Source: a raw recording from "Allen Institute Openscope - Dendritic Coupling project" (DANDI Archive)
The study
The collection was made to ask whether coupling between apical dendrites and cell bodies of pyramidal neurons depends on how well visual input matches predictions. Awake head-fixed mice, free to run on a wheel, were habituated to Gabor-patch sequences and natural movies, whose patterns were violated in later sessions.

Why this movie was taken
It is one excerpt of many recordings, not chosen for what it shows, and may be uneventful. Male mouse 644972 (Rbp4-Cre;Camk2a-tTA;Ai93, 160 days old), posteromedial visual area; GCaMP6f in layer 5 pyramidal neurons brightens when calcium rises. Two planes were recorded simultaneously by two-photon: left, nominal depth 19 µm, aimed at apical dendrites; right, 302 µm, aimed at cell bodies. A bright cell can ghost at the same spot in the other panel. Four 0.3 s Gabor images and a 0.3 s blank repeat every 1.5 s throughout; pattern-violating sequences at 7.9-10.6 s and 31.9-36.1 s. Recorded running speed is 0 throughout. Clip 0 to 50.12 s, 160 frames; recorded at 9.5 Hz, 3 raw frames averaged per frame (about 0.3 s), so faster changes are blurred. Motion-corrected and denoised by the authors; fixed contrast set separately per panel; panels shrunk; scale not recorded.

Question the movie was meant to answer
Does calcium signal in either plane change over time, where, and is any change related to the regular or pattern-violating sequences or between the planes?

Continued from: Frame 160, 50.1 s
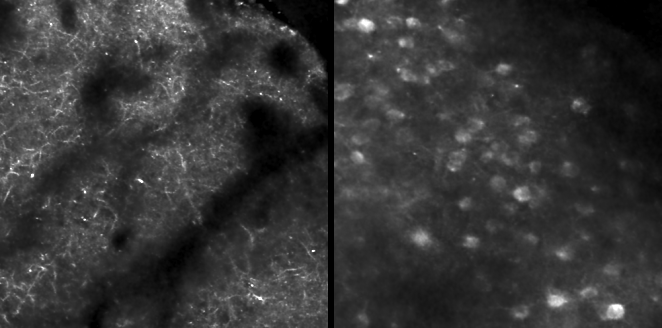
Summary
Layer 5 pyramidal neurons combine input to deep basal dendrites with input to a tuft under the pia; back-propagating and dendritic calcium spikes can link the two. GCaMP6f reports calcium entry during this activity. Throughout the clip, neurons mostly take turns: flares involve one or a few somata and usually last about a second, over a steadier background.

Tuft activity ranges from short segments (0.6, 5.7, 8.5 s) to several separated or forked branches (11.3, 18.6, 22.7, 46.0 s). The same branch sets return with the same deep cell: one set with a diffuse cell at 6.6, 33.4, 38.1 and 50.1 s, a long branch and its companions with another diffuse cell at 11.3, 43.2 and 46.3 s, and short segments with a repeatedly bursting cell at 5.7, 7.9, 20.5 and 44.1 s. A long somatic burst at 23.3-24.6 s and its repeat at 38.1 s recruit the same few tuft segments. Both planes also brighten diffusely at 22.7 s and more weakly at 6.3 and 49.8 s.

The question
The movie answers partly. Calcium clearly changes in both planes: compare the central soma at 0.0 and 20.8 s, or the bursting neuron at 24.0 and 41.3 s. Several soma-tuft pairings recur more than chance timing would predict, and some reappear in other recordings of this field on different days, which supports real coupling although branches cannot be traced. Coupling varies from burst to burst. Round spots directly over saturated somata (0.0, 4.4, 20.8, 24.0 s) are probably ghosts and do not count.

No reliable locking of the field-averaged signal to the 1.5 s image cycle was found in either plane. The first violation (7.9-10.6 s) evoked only local events, and its strongest somatic flares began just before it. Joint activity at 33.4 s fell within the second, but the same set fired during regular images. Activity in neither violation exceeded what chance timing gives; two violations cannot establish or exclude an effect.

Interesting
1. The cell that burst at 5.7, 20.5 and 44.1 s lit the same tuft segment each time, yet at 18.3 s it saturated while that segment barely rose. In other work on layer 5, around 40% of somatic events fade before the tuft, probably low-frequency spiking, while bursts or strong tuft input couple the two (PMC6974354). Burst rate or inhibition might decide. Moderate confidence in the pairing, low in the cause. Trace its apical dendrite in a volume, then image both compartments quickly while silencing somatostatin interneurons.

2. Calcium fell in basal branches by 24.6 s while their soma stayed saturated; tuft segments behaved similarly at 21.1 and 38.8 s. Faster clearance in thin dendrites, or continued spiking that no longer filled them, could explain this. The basal difference is fairly certain, its cause is not. Evoke known spike trains by patch clamp with unsaturated imaging.

3. Both planes brightened by about 12-15% at 22.7 s, and five somata rose together on a smaller diffuse rise at 49.8 s, without running. Shared input or an arousal shift could do this; a gain change could contribute to the diffuse part. Compare such events with shuffled activity, pupil size, whisking and a calcium-independent signal over longer recordings.

